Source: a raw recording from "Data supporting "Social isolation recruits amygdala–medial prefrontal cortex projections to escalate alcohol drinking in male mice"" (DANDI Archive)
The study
The authors image neurons of the basolateral amygdala or medial prefrontal cortex in male mice, before or during social isolation, and ask how isolation and the amygdala-prefrontal pathway affect alcohol drinking and neural responses to alcohol and social contact.

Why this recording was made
It is one trial (8 of 30) of a cued 10% sucrose versus water session, before isolation, in freely moving mouse Cohort13b-M3-3. It was not chosen for its content and may be uneventful. Prelimbic neurons express GCaMP7f (brighter when a neuron is active), seen by one-photon miniscope through a GRIN lens. Left: background-filtered fluorescence. Right: rise above each pixel's 25th percentile in the clip, a difference, not dF/F. There are 200 frames, each averaging 3 raw frames, about 0.3 s apart, from 0 to 59.7 s. A cue light at 9.8 s signals about a minute of access to the sucrose bottle only. Logged licks: none for sucrose; water at 14.0-14.1, 17.5-17.8 and 20.1-20.7 s, although only sucrose was offered. No optogenetic stimulation is listed for this trial. Spatial scale is not recorded; motion and bleaching are uncorrected; the view may be rotated or mirrored.

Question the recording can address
Does prelimbic activity change during the trial, and if so where in the field and when relative to the cue and licks?

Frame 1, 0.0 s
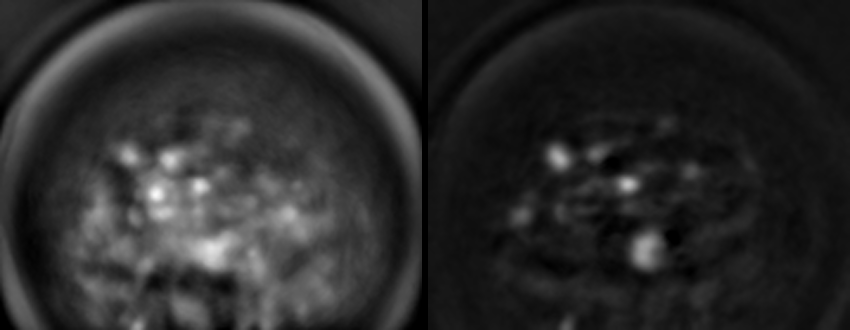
Prelimbic neurons are already active here, almost 10 s before the cue, and the activity is sparse. A handful of compact sources stand above their own low level for the clip: one strong source near the middle of the field, another toward one flank, a broader one below them, and several weaker ones. The broad source may be a neuron out of focus or two overlapping cells. Many sources that are bright in the filtered view barely appear in the difference view, so brightness there does not by itself mean firing now. Dark patches beside some active sources could reflect small tissue shifts as well as quieter neighbours.

The prelimbic cortex contains mostly excitatory pyramidal neurons, restrained by local interneurons, and receives input from amygdala, thalamus and hippocampus. When a neuron fires, calcium enters through voltage-gated channels and binds GCaMP7f, which brightens within a fraction of a second and fades more slowly, so each frame reports recent spiking, smoothed. Cell type cannot be told from these images.

In other work, prelimbic ensembles respond to reward cues, approach and consumption. This trial asks whether cells here change around the sucrose cue or the licks. The present pattern is a pre-cue snapshot, probably ongoing activity tied to the mouse's behaviour or internal state.

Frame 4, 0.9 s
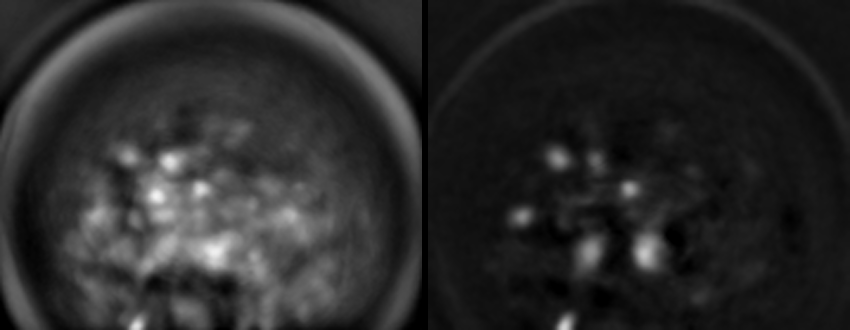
A previously quiet prelimbic source has joined the active set, about 9 s before the cue. Beside the broad source, a patch of similar size is barely detectable at 0.3 s, clear by 0.6 s and brighter still at 0.9 s. That stepwise climb fits calcium building up over a short burst of spikes, probably in one neuron slightly out of focus. A source at the field's lower edge brightens over the same interval, and one on the flank rises mostly in the first 0.3 s and then holds.

Meanwhile the central source and the upper flank source dim gradually, as expected if their firing has slowed and calcium is being cleared. The broad source stays high, so it is probably still spiking. Neighbours rising and falling independently argues against a field-wide artefact, although the lens rim shows a slight shift at 0.9 s. With no cue or lick yet, this turnover is ongoing activity of unknown trigger, and a baseline for judging later responses.

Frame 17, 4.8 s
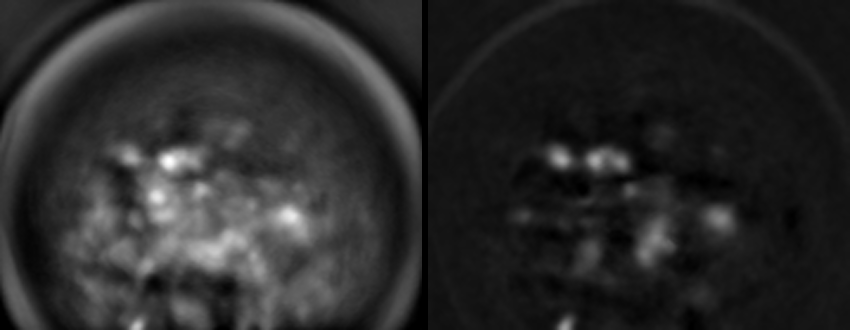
Prelimbic activity passes to a partly different set of neurons, still five seconds before the cue. The central source, the lower flank source and the patch that lit up by 0.9 s all fade over several seconds, as expected when spiking slows and calcium is cleared. The upper flank source instead rebrightens, peaking around 3.0-3.6 s, so it probably fired again. A broad source on the opposite flank emerges faintly at 3.0 s and is clear by 3.6 s, and a compact one appears at 4.2 s beside an upper source that also strengthens.

The broad lower source dims at its original spot while its upper part brightens, favouring the overlapping-cells reading: one neuron quiets as its neighbour becomes active. At 4.8 s, streaks across the field and a sharper lens rim suggest tissue movement, so that frame's shapes and brightness are less reliable, but the turnover began earlier. Its behavioural trigger is unknown.

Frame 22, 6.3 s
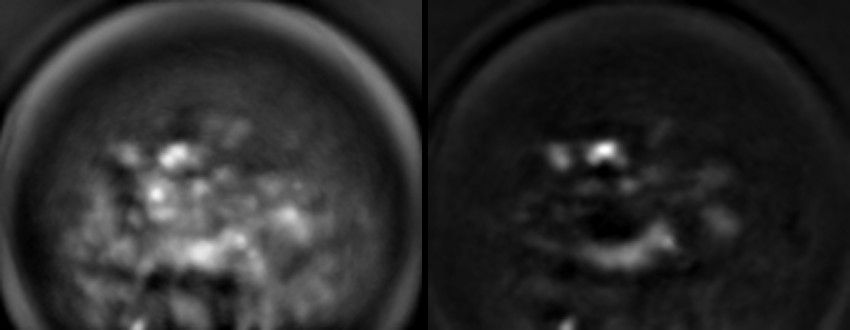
Prelimbic activity is still being redistributed about 3.5 s before the cue, with the strongest rise in the upper pair of sources. By 5.1 s their signal forms an arch, and its crest brightens step by step to 6.3 s while the two ends do not keep pace. A third, overlapping neuron may be accumulating calcium through continued firing, although a small displacement of the pair could contribute. The opposite-flank source fades gradually, consistent with slower firing and calcium clearance, while a faint source appears above it from 5.4 s.

At the upper end of the lower broad source, a small compact cell climbs from about 4.2 s and peaks near 5.7 s, while signal below it builds from about 5.1 s into a crescent. Both brighten in the filtered view before the lens rim changes at 6.3 s, so new firing in neighbouring cells probably starts the crescent. A dark hollow deepens alongside, and tissue movement or refocusing may add to its stretched shape at 6.0-6.3 s. The behavioural trigger remains unknown.

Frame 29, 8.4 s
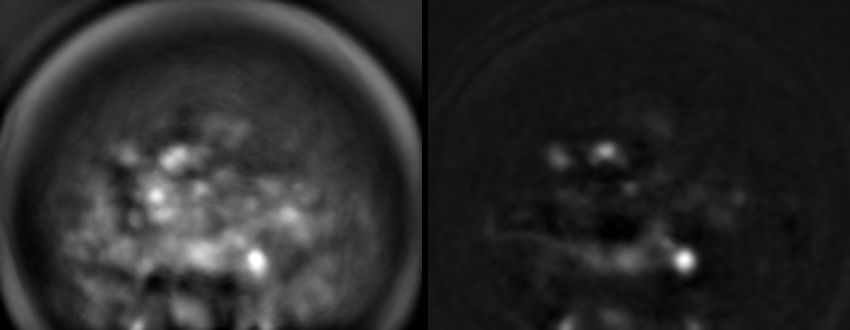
One prelimbic neuron begins a strong, sustained activation about three seconds before the cue. Its compact signal is faint at the end of the lower crescent at 6.6 s, distinct by 6.9 s and brighter at each step to 8.4 s, when it is the strongest rise in the field. GCaMP7f responds to a brief burst within a fraction of a second, so a climb of nearly 2 s probably means repeated firing adding calcium faster than the cell clears it. The source stays round and in place and also brightens in the filtered view, which makes tissue movement an unlikely cause.

The upper pair, especially its arched member, and the opposite-flank source meanwhile fade gradually, consistent with slowing spiking. The crescent dips slightly as the lens-rim difference subsides near 7.2 s, but its centre keeps more than half of its rise and then fades slowly. Displacement therefore explains only part of it, and real firing in the cells beneath is likely. Faint sources emerging at the lower edge from 7.8 s could be new activity or tissue displacement. Because the strong neuron's rise precedes the cue, the light cannot have triggered it.

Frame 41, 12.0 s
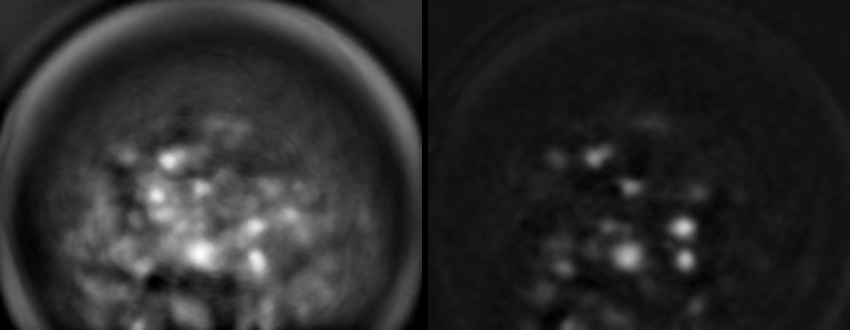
Prelimbic activity spreads through a staggered sequence of neurons spanning the cue, rather than in one cue-locked burst. The neuron that began climbing at 6.6 s peaks near 9.0 s and then dims steadily, so its firing has probably slowed before the light. The rounded source at the crescent's centre is already rising by 9.0 s, before the 9.8 s cue, then peaks around 10.2-10.5 s. A weaker source farther up the flank also starts before the cue and fades after 10.2 s.

One neuron fits a cue response better: beside the fading compact cell, a flank source is quiet through 9.6 s, first brightens at 9.9 s, right after the light, then builds to about 11.7 s and holds. From 11.1-11.7 s, nearly 2 s after the cue, the upper source, the central source and the arched source below it also begin to rise, and a lower-flank source joins. With ongoing turnover and one trial, coincidence or movement-related firing remain possible. Streaks and rim changes at 9.0-9.6 s show tissue displacement, but the growing round sources outlast it. No lick has yet been logged.

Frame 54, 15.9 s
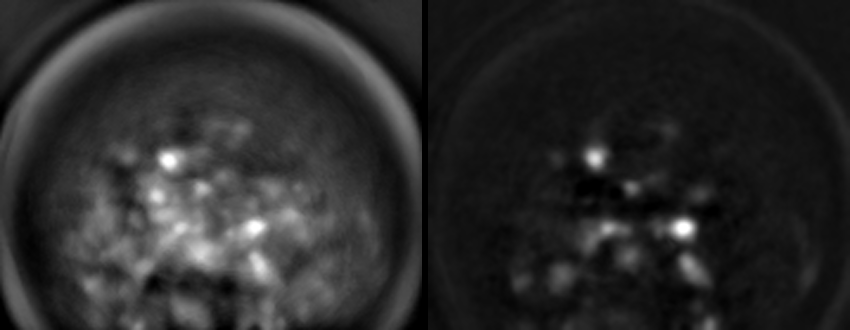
A new round of prelimbic firing begins within about a second of the first logged water lick, in at least five separate neurons. The central source steps up at 14.4 s. The upper of the two adjacent compact flank cells, which first rose at 9.9 s, dims to 14.4 s and then turns upward at 14.7 s. The upper source follows at 15.0 s, and two opposite-flank sources and the arched source join by 15.6 s. They stay in place and brighten in the filtered view too, so spiking is more likely than movement.

Before the lick, the arched source near the centre strengthens by 12.6-13.2 s and a diffuse patch joins beside it by 13.8 s, while the rounded source below fades slowly as calcium clears. That shift therefore cannot be a response to licking at 14.0 s. The later round could reflect lick outcome, movement or ongoing turnover; a single brief lick cannot separate these.

The lower compact flank source becomes elongated from 15.0-15.3 s, perhaps because an overlapping neighbour joins, although rim changes and dark bands leave tissue displacement possible.

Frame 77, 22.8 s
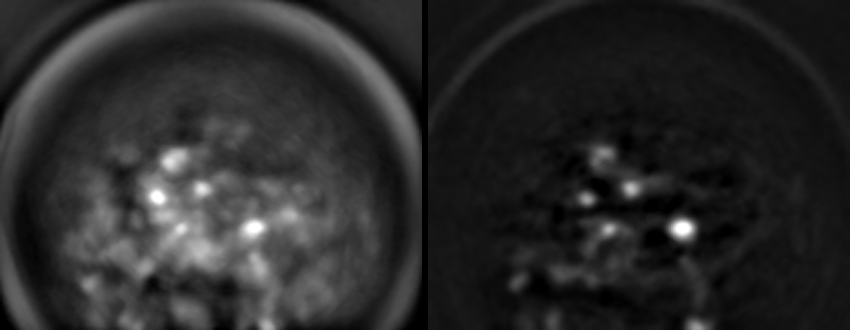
One prelimbic neuron dominates both later water-lick bouts, though its firing probably waxes and wanes. The upper compact flank cell remains the brightest source through 22.8 s, but its centre is clipped from about 16 s and cannot show whether firing is steady. Its less clipped edge climbs to about 18.9 s, dips to 20.7 s, recovers slightly by 21.6 s and then falls. That fits one broad rise spanning the second bout, perhaps with a small renewal just after the third, better than a response to individual licks.

Other cells turn over around it. The central source above the arch strengthens from 16.5-16.8 s, before the 17.5 s lick, so it could relate to approach but cannot be a response to that lick; it rises again at 20.4 s, just after the third bout starts. Two opposite-flank sources are also stronger by 17.1 s and fade after 19.2 s. The upper and arched sources renew together from 18.9 s, before the 20.1 s lick. A neighbour probably joins the upper source by 20.4-21.6 s, then both dim. From 22.2 s, about 1.5 s after licking ends, a compact cell between the upper source and the arch becomes distinct and brightens in the filtered view too, favouring new spiking, although dark streaks and rim changes show tissue displacement.

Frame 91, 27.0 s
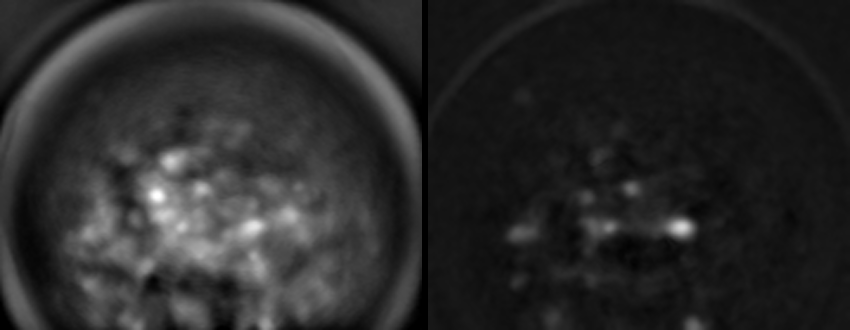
Prelimbic activity winds down after licking ends, with several neurons fading together and little new firing to replace them. The upper source, the compact cell that became distinct at 22.8 s and its compact neighbour all dim progressively from 23.4 s; by 27.0 s the upper source is nearly gone and the other two are weak. The strong flank cell remains the brightest source. Its clipped centre looks steady to about 24 s, but its edge is already dimming, so its decline probably began near 22 s, about a second after the last logged lick. Cells in this field have been taking about 3-5 s to lose half their signal, far longer than the roughly 0.1 s reported for GCaMP7f in visual cortex (PMC10060165). Either firing tapers or calcium clears slowly after strong bouts, so lingering brightness does not prove continued firing.

A broad source on the opposite flank starts rising at about 25.5 s and holds at 27.0 s as displacement eases, which favours new spiking there. Signal also extends beside the arched source, but streaks at 26.4 s leave that tentative. The faint band joining the arch and flank cell could be neuropil or a focus shift. What ended the earlier activity is unknown.

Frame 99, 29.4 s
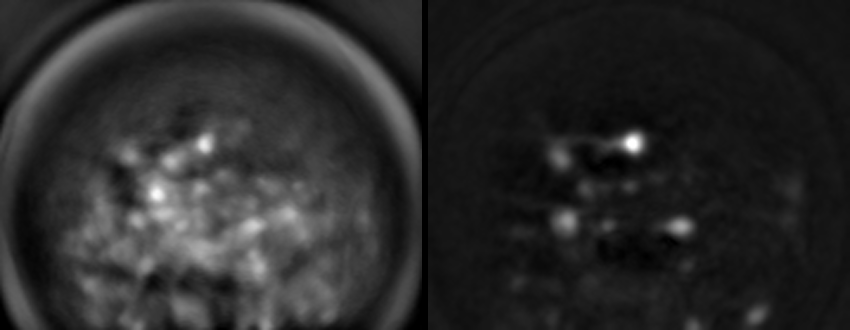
Prelimbic activity picks up again as a new group of neurons is recruited one after another, about 7 s after the last logged lick and 18 s after the cue. An oval source toward the opposite flank appears by 27.9 s, peaks near 28.5 s and then dims, consistent with a short bout of firing. Beside the nearly silent upper source, a compact cell is faint at 28.2 s, distinct at 28.5 s and the field's strongest by 29.1-29.4 s. It also brightens sharply in the filtered view, so spiking is likely. A rounder, broader source, perhaps a slightly defocused neuron, becomes clear at 29.1 s and is still rising, as is one near the lower edge.

The long-active flank cell keeps dimming through this, so the new recruitment is not a general rise. The opposite-flank source that rose near 26 s fades smoothly over about 3 s rather than dropping as the displacement eases, as expected for clearing calcium after real firing. No logged event explains the new firing; unrecorded behaviour or ongoing turnover could.

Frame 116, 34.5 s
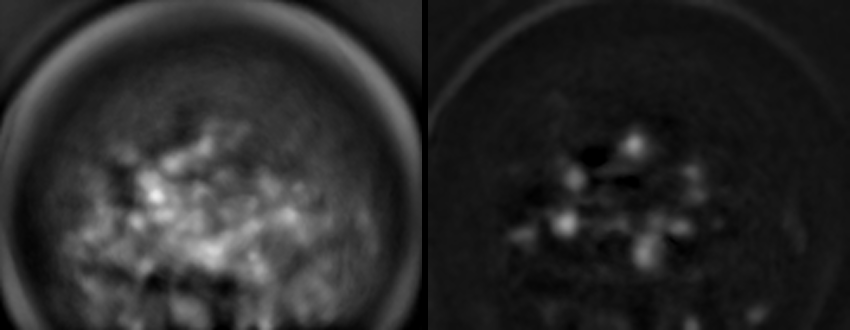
Prelimbic activity passes from the group recruited around 28-29 s to a new set, well after the cue and the last logged lick. The round, broader source peaks around 30.6 s and loses about half its rise over 4 s, and the compact upper cell declines similarly from its earlier peak; firing may taper, or calcium may clear slowly after a strong bout. A neighbour beside the compact cell jumps at 30.9-31.2 s in both views and is nearly gone by 33.6 s, consistent with a short burst. Two weaker sources between the round cell and the long-active flank cell strengthen by 31.2-31.5 s and then fade. The oval source is weak by 33.6 s, while the flank cell is dim but still distinct.

The new set begins with a broad source below the flank cell, which rises from 33.3 s. About a second later, at 33.9-34.2 s, a cell below the oval source and fainter sources on both flanks brighten nearly together. The two strongest also brighten in the filtered view. Rim differences indicate displacement, but a similar one at 31.2 s lacked these sources, so new firing is likely; shared drive is possible but not shown. Its trigger is unknown.

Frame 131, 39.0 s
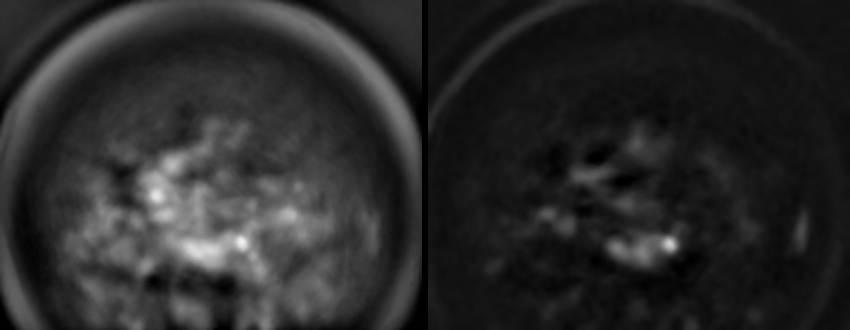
The prelimbic group recruited at 33-34 s quiets over several seconds, while one new neuron becomes strongly active and others begin to join it. The broad lower source brightens to about 35.4-35.7 s and then declines slowly. The upper compact cell and the two flank cells dim gradually, consistent with slowing firing and calcium clearance. These sources outlast the rim difference, which subsides by 36.0-37.5 s, strengthening the case for real firing; the faint opposite-flank pair also fades smoothly over 2-3 s, as clearing calcium would.

A small, sharp source emerges at the broad source's edge from about 36.5 s, is distinct by 38.4 s and is the field's strongest at 39.0 s. It also brightens in the filtered view, so it is probably a separate, better-focused neuron firing repeatedly. It rises about 27 s after the cue and 16 s after the last logged lick, so neither is an obvious trigger. At 38.7 s the broad source's other end and two adjacent central sources begin to brighten within about 0.3 s of one another, in both views. Brief common input could recruit them together, though coincidence is possible, and returning rim changes and dark bands add some uncertainty.

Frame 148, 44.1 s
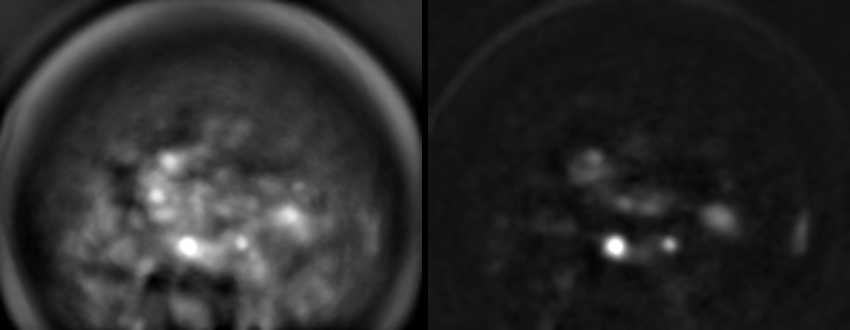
One prelimbic neuron takes over as the brightest in the field, having begun about 29 s after the cue. It lies at the end of the broad lower source that started to brighten at 38.7 s. Its signal sharpens into a round cell by 40.8 s and stays near the display's limit through 44.1 s, also strong in the filtered view. Because it outlasts the rim difference, real spiking is well supported. A slight dip near 42.3-42.6 s coincides with tissue displacement, so it does not show separate bouts.

The small, sharp neuron at the other end dims gradually after about 40 s, and the broad signal between them fades, so these behave as separate sources. Two adjacent central cells, rising since 38.7 s alongside the round cell, peak near 40.5 s and taper, suggesting brief shared drive or coincidence.

From 42.3-43.2 s, a broad opposite-flank source and then an upper group emerge, both brighter in the filtered view by 44.1 s. New firing is likely, although the upper group replaces a dark hollow, so settling tissue may contribute. No logged event explains this recruitment.

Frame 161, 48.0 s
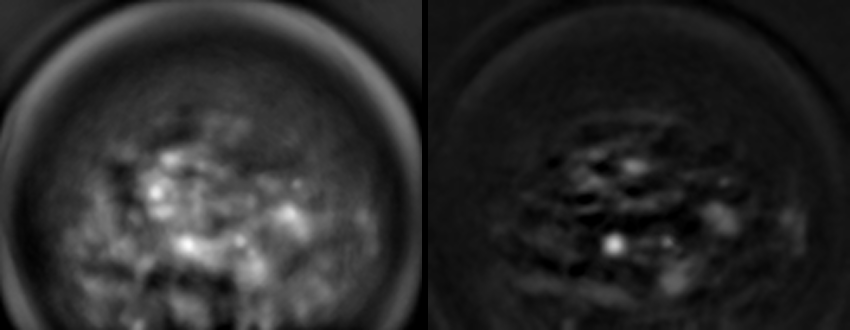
Prelimbic activity passes gradually from the leading neuron toward newly recruited cells. The round cell at the end of the broad lower source stays near the display's limit to about 45 s, then dims steadily in both views yet is still the strongest rise at 48.0 s. Its firing may taper, or it may have stopped and left calcium that clears slowly; neurons across this field commonly take 3-5 s to lose half their signal. The small, sharp neuron continues to fade, and the two central cells weaken too.

The broad opposite-flank source eases by 45.3 s, rebrightens in both views by 45.9-46.2 s and then declines, consistent with a second bout of spiking. The upper group persists at 46.2 s with little displacement visible, which favours real activity, but it later fragments among dark bands.

Two sources appear by 47.4 s and strengthen at 48.0 s: one beside the upper group, and a broad one below the small neuron that also brightens in the filtered view. Tissue movement is strong at 48.0 s, but similar streaks at 46.8 s lacked both, so new firing is likely. No logged event explains it.

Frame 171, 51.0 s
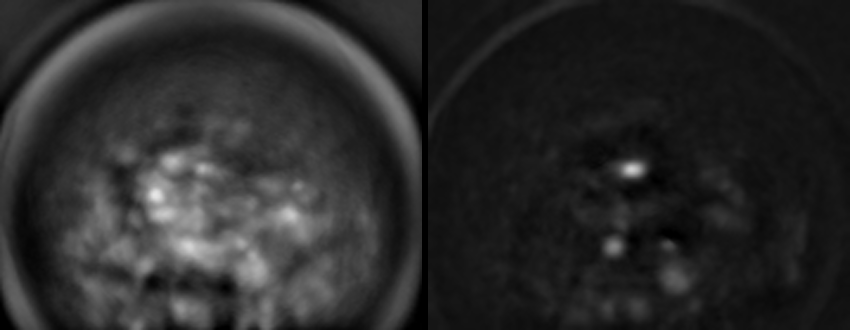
Prelimbic activity concentrates in one of the neurons recruited near 47-48 s, while most other active cells quiet. The source beside the former upper group climbs steadily to about 50.1-50.4 s, overtakes the round lower cell and is still strong at 51.0 s, becoming more distinct in the filtered view too. It persists in place after the streaks of 48.0 s clear, so spiking is now well supported, and the climb of about 2 s suggests repeated firing. The upper group's fragments vanish with those streaks, so movement probably shaped their last appearance.

The round cell continues its slow taper. The broad source below the small neuron peaks around 48.6 s and then fades gradually, as expected for a shorter bout of firing, and the opposite-flank source also declines. A faint oblique band at 48.6-48.9 s gives way to a diffuse one between the upper and round cells; neuropil, weak out-of-focus cells or residual displacement could explain either. No logged event accounts for the shift.

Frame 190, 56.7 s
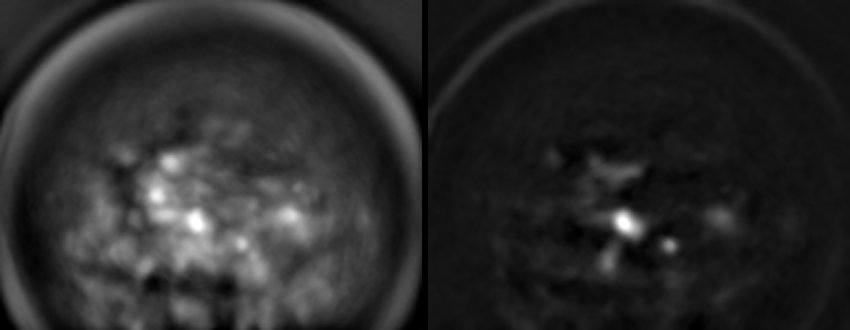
Prelimbic activity moves to a central neuron that fires in two stages, starting about 42 s after the cue. This cell lies between the upper source and the round lower cell. It is distinct by 51.9 s, eases by 54.0 s, then climbs again from 54.9 s and is the field's strongest at 56.4-56.7 s. It brightens sharply in the filtered view too, so a second, stronger bout of spiking is likely. Its widening by 56.7 s could mean an overlapping neighbour has joined.

The upper source and round cell fade meanwhile. The small, sharp neuron reactivates from 53.4 s, peaks near 54.9 s and eases, and a compact cell beside the upper source brightens almost with it, near 54.0 s. The broad source below the small neuron held until about 52.8 s, so its earlier fade was not continuous. An opposite-flank source is clear at 52.8 s, weakens, then partly returns.

From 55.5-55.8 s, an elongated signal reaches past the round cell's position; a neighbouring cell, neuropil or tissue displacement could explain it. With the last lick nearly 35 s earlier, no logged event accounts for the central cell's surge.

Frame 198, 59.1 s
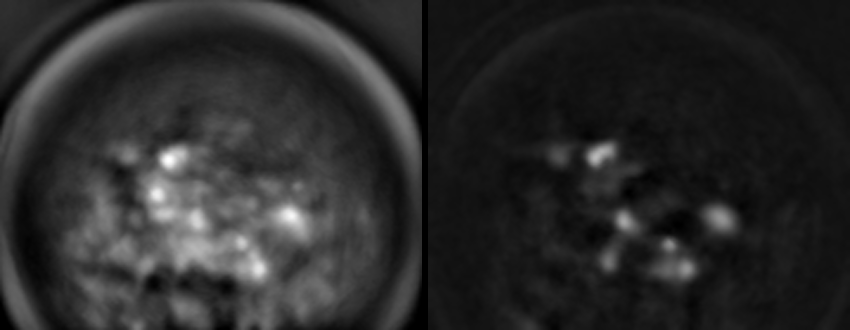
Prelimbic activity spreads from one dominant neuron to several as the recording nears its end. The central cell dims steadily after 57.0 s in both views, so its surge is probably over, while the opposite-flank source climbs to about 58.2 s and then eases. The compact upper neuron that was briefly active near 54 s brightens again by 57.6 s and is strong by 58.2 s; a second lobe then grows beside it, probably an overlapping neighbour. Below the small, sharp neuron, a source builds from 57.0 s, and a fainter patch joins its side by 58.8 s.

Tissue displacement is strong at 57.6 s, but these sources persist after the rim difference subsides at 58.2 s and the main ones brighten in the filtered view, supporting real spiking. The elongated signal near the round cell also outlasts it, making displacement alone less likely there. Their overlapping but unequal timing suggests loosely shared drive or ordinary turnover; no logged lick or cue explains it.

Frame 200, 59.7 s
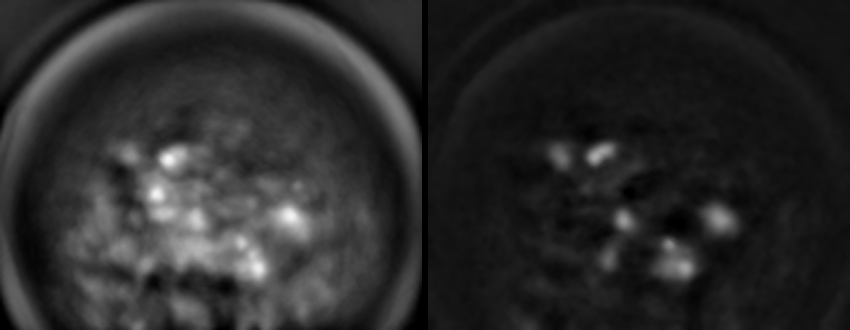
Most active prelimbic neurons hold or ease over these last 0.6 s, while one beside the upper pair joins them. The compact upper neuron and its overlapping neighbour dim slightly, the small, sharp neuron and central cell ease too, and the elongated signal near the round cell weakens, consistent with slowing firing and calcium clearance. The opposite-flank source changes little. Below the small neuron, the fainter patch fills in beside the brighter source, so a second cell or nearby neuropil may be joining in. The source beside the upper pair, already rising at 59.1 s, strengthens at 59.4 s and then holds. It lies where the upper flank source was active at the start and brightens clearly in the filtered view, so renewed firing there is likely, although dark hollows nearby leave some displacement possible.

Across the trial, small, shifting groups of neurons were active before, during and long after the cue and licks. A few rises fell near those events, but no field-wide response appeared, and one trial without logged sucrose licks cannot separate event-related firing from ongoing turnover.

